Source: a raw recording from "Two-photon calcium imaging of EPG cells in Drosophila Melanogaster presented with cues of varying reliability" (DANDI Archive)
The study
The authors image EPG head-direction (compass) neurons in head-fixed Drosophila walking on an air-supported ball, with a visual stripe and/or wind as direction cues, to ask how cue reliability shapes the head-direction signal and how cues are combined and learned.

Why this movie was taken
It is one of many recordings, not chosen for its content. An adult female (fly 65, 60D05/GCaMP7f) sees a bright stripe rotating in open loop, independent of her turns; stripe speed, direction and position are not given. GCaMP7f brightens with calcium, a proxy for activity. The protocerebral bridge, where EPG axons tile a row of glomeruli, runs across the frame. Top: fluorescence, mean of 12 planes. Bottom: same view, rise above each pixel's 20th percentile in the clip; leftover brain movement also shows there. Two volumes are averaged per frame: 138 frames, about 0.22 s apart, 0 to 29.88 s. In-plane motion was corrected (up to 4.5 raw px); depth cannot be separated. Contrast is fixed; the view is rotated and possibly mirrored; scale unknown. Cumulative heading on the ball was about 116° at 5 s, 287° at 10 s, 491° at 15 s, 489° at 20 s and 373° at 27 s.

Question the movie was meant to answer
Where along the bridge is calcium activity, and does it change over time while the stripe rotates and the fly turns?

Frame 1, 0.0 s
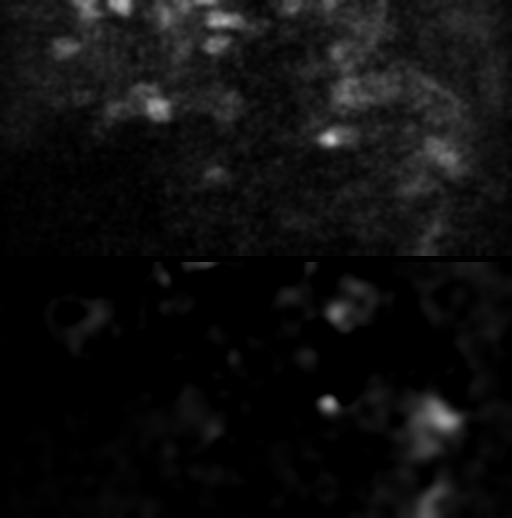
EPG neurons form the fly's compass. Each has dendrites in one wedge of the ellipsoid body and sends an axon to one glomerulus of the protocerebral bridge. From other work, local excitation and broad inhibition hold a single bump of activity on the ring. The bridge receives that bump as two copies, one per half (PMC9477501), which shift along the glomeruli as the fly's heading estimate changes. Self-motion input, through partner neurons such as PENs, pushes the bump when the fly turns (PMC5440168), while ring neurons carrying visual input, most of them inhibitory, anchor it to a landmark. Here the stripe rotates regardless of the fly's turns, so the two sources can conflict, and the bump's path could show which one the compass follows.

No bump can be located yet. The patch toward the outer part of one bridge half, the streak beyond it and the small spot near the midline look active, but the same three features mark the first sample of another recording of this fly. They therefore probably reflect the imaging volume settling at a different depth, not EPG calcium. The opposite half shows only faint rises. Compact bright spots, probably cell bodies or neurite bundles, stand out in raw fluorescence, and most barely rise above their own baseline, so brightness alone does not mark activity.

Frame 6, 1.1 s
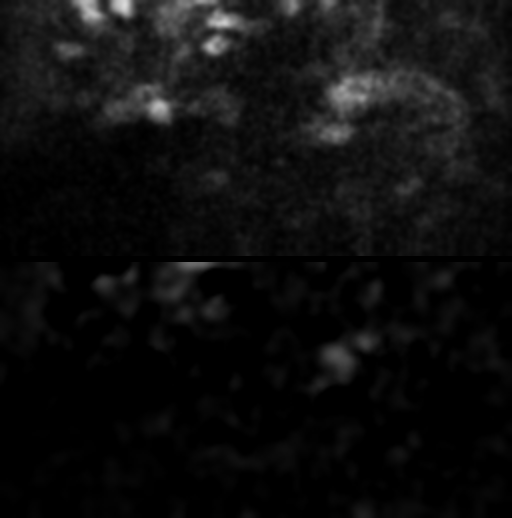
EPG activity is building at the inner end of one bridge half, nearest the midline. GCaMP7f there rises over the last three samples, from about 0.7 s to 1.1 s, with a smaller patch just beside it, while the outer arch stays near baseline. This gradual growth in one place fits a few neighbouring EPG axons gaining drive, perhaps as the bump strengthens or moves into these glomeruli. The fly turns only about 18° in the first second. No clear patch travels along the arch, so drift cannot be told from local strengthening, and the cause, self-motion or stripe, is open. The other half shows no matching rise.

From the second sample on, the whole arch is in view and the surrounding tissue keeps the same appearance, so this rise is the first that can be read as calcium.

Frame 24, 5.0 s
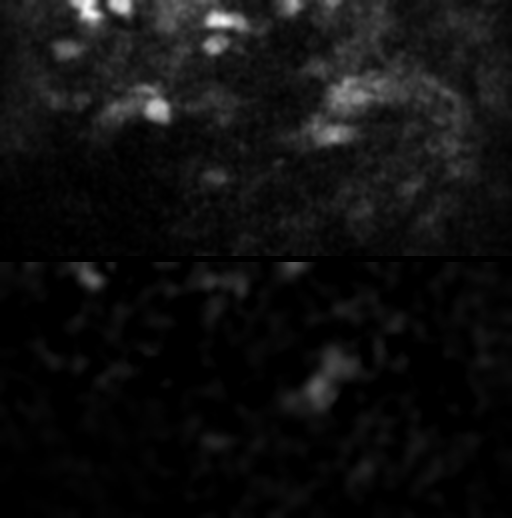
The EPG activity bump, if this patch is the bump, first strengthens and then slides a short way toward the midline end of its bridge half. GCaMP7f peaks there near 1.7 s and spreads outward along the arch by 2.4 s. From about 3.1 s its centre shifts to the innermost tip, where it sits alone at 4.4 s; by 5.0 s the neighbouring part is faintly up again.

A bump shifts when EPGs on one side gain drive while those behind are inhibited, so this probably reflects a small change in the heading estimate. Between 2 and 5 s the fly turns about 95°, which at roughly 45° per glomerulus would mean about two glomeruli, but the bump moves only about one. Self-motion alone would therefore have to act at low gain, and with the stripe's motion unknown, neither cue can be credited.

The other half shows a slow, faint rise at its far outer end, where the mirror copy of a bump at the tip would lie. It is too weak and gradual, and too close to a similar small rise in neighbouring tissue, to count as a clear second copy.

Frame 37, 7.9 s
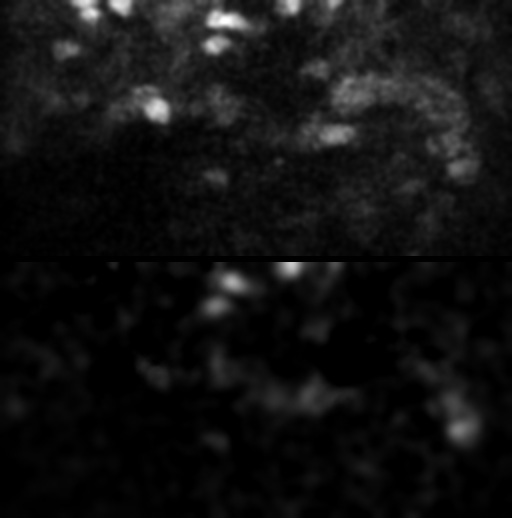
The EPG bump reaches the midline end of its bridge half, holds there, and then begins to wrap around. By 5.9 s the neighbouring part of the arch has fallen back, leaving GCaMP7f concentrated at the innermost tip, where it stays up through 7.4 s. The outer end of the same arch rises briefly near 6.3 s, sinks by 7.2 s and returns more strongly at 7.9 s. By then the tip has dimmed, a faint band extends past it toward the opposite half, and the midline side of that half is up, while the stretch of arch between tip and outer end stays low.

Each half maps roughly the whole ring, so the tip and the outer end are ring neighbours, and a copy leaving at the midline should re-enter at the outer end. The fly turns steadily over this period, but the repeated flicker of the outer end hints at a rhythm. Three other flies in this rotating-stripe protocol show bridge activity cycling every 1.9 s, one while hardly turning, so visual drive is a plausible source.

Compact spots above the bridge also rise. In another recording of this fly the same spots brighten with the same outer stretch of bridge, so they are probably EPG cell bodies sharing the bump's calcium.

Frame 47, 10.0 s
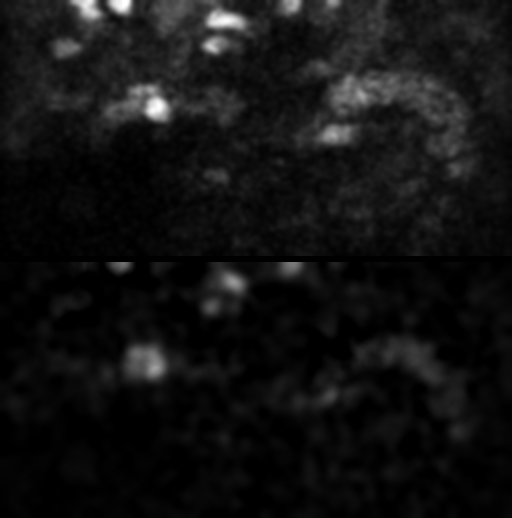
The EPG activity does not simply travel on from the outer end; it swings back and then reappears more broadly. GCaMP7f at the outer end of the clearer half fades between 7.9 and 9.4 s, and the midline tip with the neighbouring inner arch leads again at 9.2 to 9.4 s. By 10.0 s the tip has dimmed and a broad, weak rise covers the crown and outer limb instead.

In the opposite half, the midline side, up at 7.9 s, falls back by 9.2 s, while a patch farther out, around a bright compact structure, climbs from 8.3 s and is clearly elevated by 10.0 s. This is the first clear candidate for a second copy. In other work, both copies shift the same way around the ring, inward in one half and outward in the other, so activity moving away from the midline here fits, although it was not seen crossing the stretch between.

The fly turns little from 8 to 9 s and only about 23° from 9 to 10 s, so these swings are larger than its turning would produce. Stripe drive is more likely, perhaps acting on a weak, spread-out bump; slow GCaMP7f decay may blur the steps.

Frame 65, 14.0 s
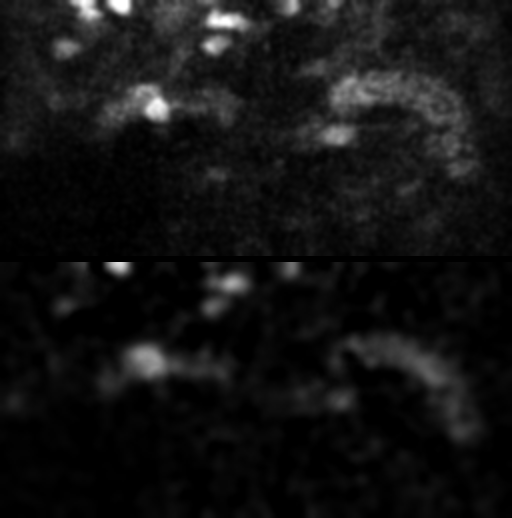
The EPG activity swings through the midline and back, then becomes broad, with the two halves now moving as a pair. GCaMP7f marks the outer limb of the clearer half at 10.7 s. At 11.1 s that limb and the crown are low while the midline tip is up, and by 11.3 to 11.6 s the rise has spread from the tip onto the inner arch. Because the crown dims as the tip rises, the shorter reading is a step across the ring's join at the midline, followed by a brief outward spread, not a sweep inward along the arch. By 11.8 to 12.0 s the tip and outer end are up again.

Over the same half second the opposite half loses its midline side and brightens toward its outer side, returning later, as a mirror copy should. By 13.5 to 14.0 s the outer limb is strongest and almost the whole arch is raised, with the opposite patch extending toward the midline.

The fly turns in one direction at 30 to 65° each second, so a swing out and back within a second is hard to derive from self-motion. Two competing inputs, the turns and the stripe, could leave the bump broad and unsettled.

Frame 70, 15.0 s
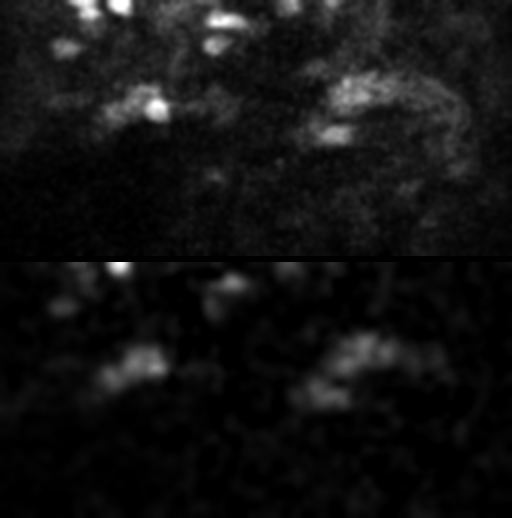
The EPG activity narrows from the broad state and moves inward along the clearer half, with matching movement in the other half. GCaMP7f peaks on the outer limb at 13.7 to 14.0 s and spreads over the crown by 14.4 s. At 14.6 s the outer limb is still up, but by 14.8 s it has fallen away and the rise sits on the inner arch, reaching the midline tip by 15.0 s. Over the same second the opposite half loses its midline-side extension and brightens toward its outer side.

Inward in one half and outward in the other is how two copies of one bump should move: inner EPGs gain drive as outer ones are inhibited. The surrounding tissue does not change its appearance during the step, which argues against tilt as the main cause.

The fly turns only about 20° between 14 and 15 s, while the bump crosses three or more glomeruli, well over 100°. Self-motion alone does not explain that. The inner lean at 15.0 s falls about 3.7 s after the one at 11.3 s, close to two cycles of the 1.9 s rhythm seen in other flies facing the rotating stripe, so the stripe is probably pulling the bump.

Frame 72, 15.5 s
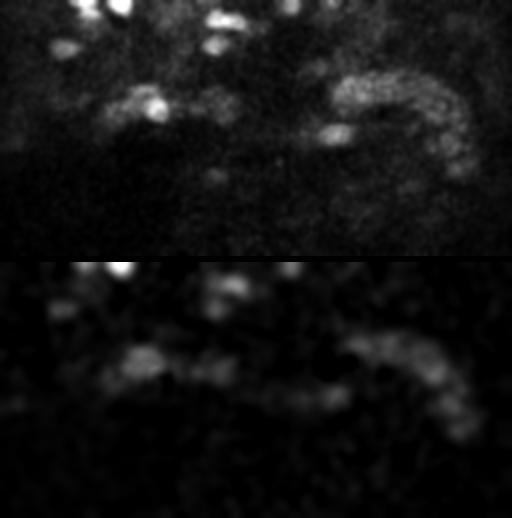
The EPG activity leaves the inner arch for the outer limb within about half a second, in both halves at once. In the clearer half, GCaMP7f stays up on the crown at 15.3 s while the far end begins to rise ahead of the stretch between. By 15.5 s the inner arch has dropped to baseline, only a weak spot remains at the midline tip, and the raised band strengthens toward the outer end. In the opposite half, the outer side fades and the midline side returns, brightest nearest the midline.

Two paths on the ring could produce this. The bump could turn back outward along the crown, or it could carry on inward through the midline and re-enter at the outer end. The end rising first, and the tip lingering after the inner arch has dimmed, favour the second, which is also the shorter way round and would complete one lap begun near 13.5 s. The persistent crown signal keeps the first possible.

The fly's net turn from 15 to 16 s is about 11° backward, far less than either path, so the stripe is the likelier driver. The inner arch dims faster than GCaMP7f decay readily explains, but the surrounding tissue shows no matching shift.

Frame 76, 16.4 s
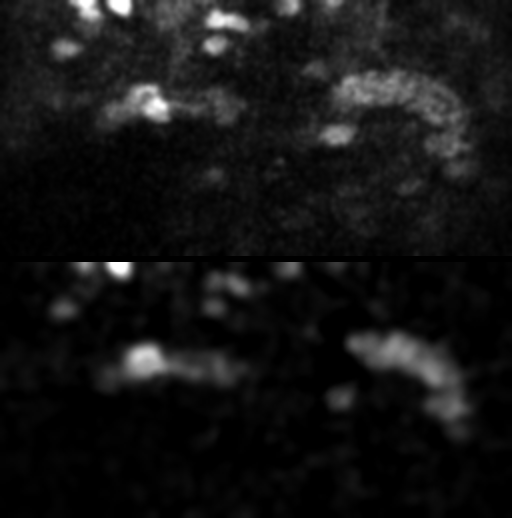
The EPG bump strengthens on the outer limb and begins to settle inward toward the crown. In the clearer half, GCaMP7f is highest at the outer end at 15.7 s, while the inner arch and midline tip fall to near baseline. By 16.1 to 16.4 s the crown has risen strongly and the far outer end has eased. In the opposite half, the midline-side extension peaks at 15.7 to 15.9 s and then dims slightly, while the patch farther out grows.

This is again inward in one half and outward in the other, as two copies of one bump should move. The step is small and both copies gain strength together, so much of the change looks like a bump building up, probably through recurrent excitation among neighbouring EPGs, as it drifts by about one glomerulus.

The gradual rise in both halves fits calcium. The fly's net turning is close to zero over this second, so the drift is not explained by a turn, and the bump may be relaxing after the faster step or still be drawn along by the stripe.

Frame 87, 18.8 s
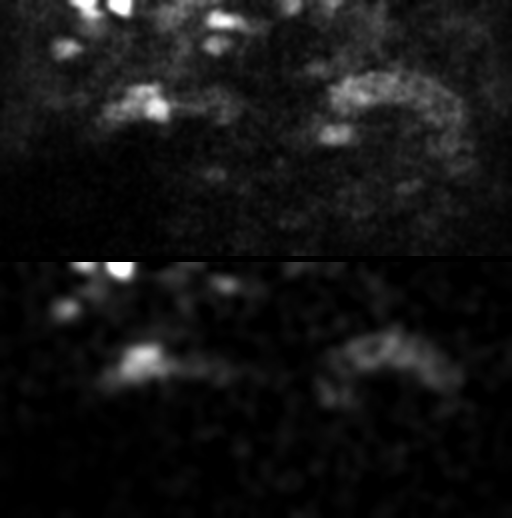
The EPG bump stays strong for about two seconds while its outer edge slowly recedes, then it makes a quick inward step. From 16.4 to 18.3 s, GCaMP7f stays up on the clearer half's crown and outer limb and on the opposite half's patch with its midline-side extension. Over that time the far outer end in one half and the midline end in the other both weaken, so the bump's centre drifts inward by roughly one glomerulus. A ring attractor can hold such a bump through recurrent excitation, with inhibition keeping other EPGs quiet, but steady sensory drive could also do so.

By 18.8 s the outer limb has dimmed and the weaker rise extends onto the inner arch. The opposite half loses most of its midline-side extension, as a paired shift predicts, though its bright patch stays put and its outer side gains little.

Net turning is small until 18 s, then the fly turns back about 29° by 19 s. Earlier forward turning went with inward drift, so this backward turn should push the bump outward; the inward step runs against it. It comes about 3.8 s after the inward lean at 15.0 s, two cycles of the 1.9 s rhythm, which points to the stripe.

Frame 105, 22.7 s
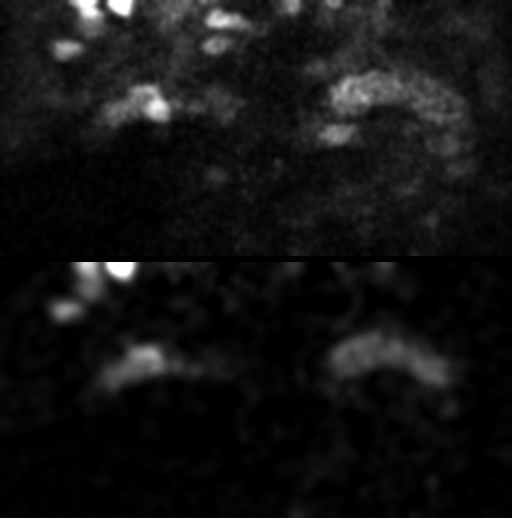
The EPG bump keeps rocking about a slowly shifting centre and ends slightly farther inward. By 19.4 s GCaMP7f again marks the clearer half's crown and outer limb, the inner arch is low, and the opposite half regains its midline-side extension. At 20.5 to 20.7 s the outer limb dims and the inner arch rises, with the opposite half's midline side fading; the outer limb then partly recovers, and by 22.5 to 22.7 s activity leans onto the inner arch again. These inward leans are about 1.9 s apart, or nearly so, and occur in both halves in opposite directions, so one bump is being pushed to and fro.

The centre settles around the crown by about 20.5 s and then stays there. The opposite patch has dimmed since 19.4 s, with less midline-side signal. Recurrent excitation probably keeps the same EPGs active while a regular input, probably the rotating stripe, tips the balance between neighbours.

The fly's heading only swings by 10 to 30° each second between 19 and 22 s, without net turning, so the slow inward drift up to 20.5 s does not come from a net turn.

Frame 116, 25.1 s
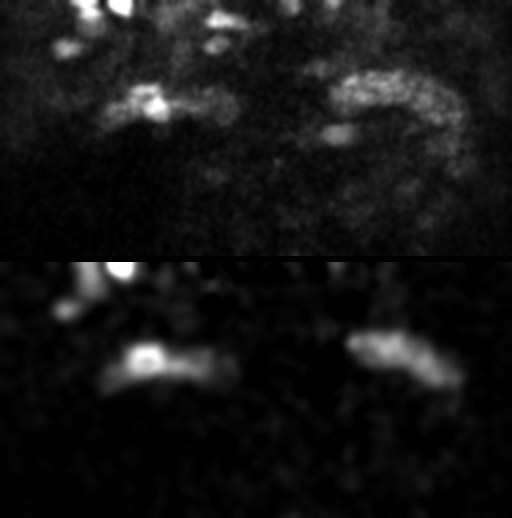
The EPG bump weakens while leaning inward, then returns abruptly, stronger and farther outward. GCaMP7f holds through 23.6 s and drops in both halves by 24.2 to 24.4 s, when what remains in the clearer half is on the inner arch and what remains in the opposite half is toward its outer side. Activity then spreads outward at 24.6 s, and by 24.9 to 25.1 s the inner arch is at baseline, the crown and outer limb are strong, and the opposite half's patch and midline-side extension are bright. The summed signal more than halves its deficit within half a second, in both halves together.

The paired change suggests that shared drive to the ring fell and returned, with recurrent excitation probably helping rebuild the bump. The weak phase coincides with an inward lean of the 1.9 s rocking, so it need not reflect a pause: the fly turned forward about 29° between 23 and 24 s.

The rebuilt bump sits outward by one to two glomeruli. The fly turns back about 60° between 24 and 25 s, the fastest reversed turn so far, which is the direction and rough size self-motion would predict. The rocking swings outward at about the same time, so both cues may contribute.

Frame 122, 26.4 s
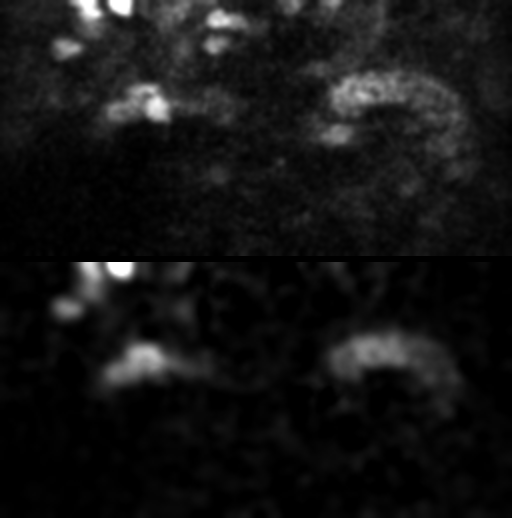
The EPG bump peaks in strength in its outward position, then swings back inward in the clearer half while weakening. Around 25.3 to 25.5 s, GCaMP7f fills the crown and outer limb there and the opposite half's patch with a strong midline-side extension, the brightest state so far. From 25.7 s the rise weakens unevenly, and between 26.0 and 26.4 s the outer limb dims while the inner arch gains. The opposite half loses most of its extension but keeps its outer side, as a second copy moving outward should. The midline tip stays near baseline, so the step is short.

Outer EPGs probably lose drive while inner neighbours gain it; a fade over about half a second is compatible with GCaMP7f decay.

The fly is still turning back at 25 to 26 s, about 36°, but slows to about 11° over the next second. The bump is strong and outward during the fast part of that turn and returns as it ends, so it does not hold the new position that path integration would predict. The inward swing comes on time for the 1.9 s rocking, which suggests that the stripe, or the bump's earlier anchoring to it, pulls it back.

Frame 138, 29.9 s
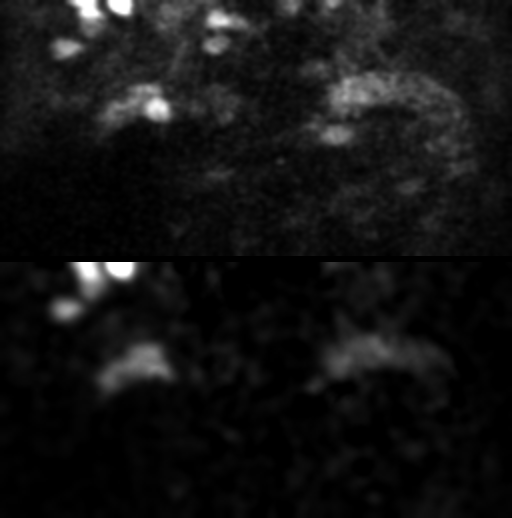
The EPG bump keeps rocking around one position to the end, so the inward swing at 26.4 s does not grow into a sweep. At 27.5 s GCaMP7f covers the clearer half's inner arch and crown with little on the outer limb. By 28.8 to 29.0 s the innermost part has dimmed and the outer limb is up, while the opposite half regains a weak midline-side signal. By 29.9 s this reverses: the midline-side signal is gone, the outer side is back, and the clearer half again leans inward.

These opposite shifts in the two halves fit one bump rocking by about a glomerulus. The rhythm is weaker and less regular here, but its outward lean near 29.0 s and inward lean at 29.9 s still suit a 1.9 s cycle, probably the stripe tipping the balance between neighbouring EPGs while recurrent excitation holds the bump near this place.

The last frame is dimmer, but the signal between 28 and 30 s is on average as strong as just before, and earlier inward leans were also weak, so this is not yet a loss of drive. The fly had nearly stopped turning by 27 s; later heading is not given.

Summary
EPG neurons carry the fly's heading estimate as a bump of activity on a ring, and their axons copy it into both halves of the protocerebral bridge. From other work, recurrent excitation and inhibition hold the bump, while self-motion and visual inputs move it. The patch at 0.0 s is a start-up artefact, also seen in another recording of this fly. From about 1 to 7.4 s, GCaMP7f rose near the midline end of the clearer half and settled at its tip. By 7.9 s the outer end was active too, as a bump wrapping around would predict. Between 8 and 14 s activity was broad and swung between tip and outer limb, and from about 11 s the two halves moved in opposite directions, as two copies should. From 13.5 to 15.5 s it ran inward to the midline tip and reappeared at the outer end, probably one lap. It then drifted inward from outer limb to crown by about 20.5 s and stayed there, rocking. Both copies weakened near 24.3 s, jumped outward and peaked near 25.4 s, then swung back by 26.4 s and rocked to the end.

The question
EPG activity clearly changes place, from the midline tip early to the crown late, with mirrored shifts in the two halves. Much of the movement is rhythmic: outer and inner glomeruli of the clearer half alternate about every 1.9 s, with the same timing from start to end, which the surrounding tissue does not show. Three other flies in the rotating-stripe protocol show the same 1.9 s period, one of them while barely turning, and a wind-only recording does not. The stripe probably sets this rhythm, though its speed is not given. Self-motion is a weaker guide: the bump moved about one glomerulus for 95° of turning between 2 and 5 s, then more than half a lap for about 20° between 14 and 15 s. One outward jump, at 24 to 25 s, does match a reversed turn of 60°. Turns are known only once per second and glomeruli are unresolved, so the share of each cue remains open.

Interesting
1. A strong bump here rocks at the presumed stripe period, whereas in another, nearly stationary fly bridge activity is switched almost completely each cycle. Active turning may make the compass resist the stripe. Confidence is high for the rhythm, moderate for the stripe, low for the resistance. Another recording of this fly lacks the rhythm, so stripe speed or coupling may differ. Test: align bump phase with the stripe trace, at several speeds and in darkness.

2. Compact spots above the bridge change as groups. A central group is raised at 7.9 s, a lateral group dominates at 22.7 and 29.9 s, and both are up at 15.5 s. In another recording of this fly, the central spots again follow the outer end of the bridge. They are probably EPG cell bodies with their own heading tuning, so their brightness is a poor focus control. Confidence is high for the switch, moderate for identity. Test: trace spots to glomeruli.

3. Both copies weaken near 24.3 s and surge by 25.4 s as the fly turns back. Over the whole clip, however, bump strength does not follow turning speed. Confidence is moderate for the change, low for its cause. Test: compare bump strength with full walking speed and stripe position, using a calcium-insensitive label to exclude focus change.

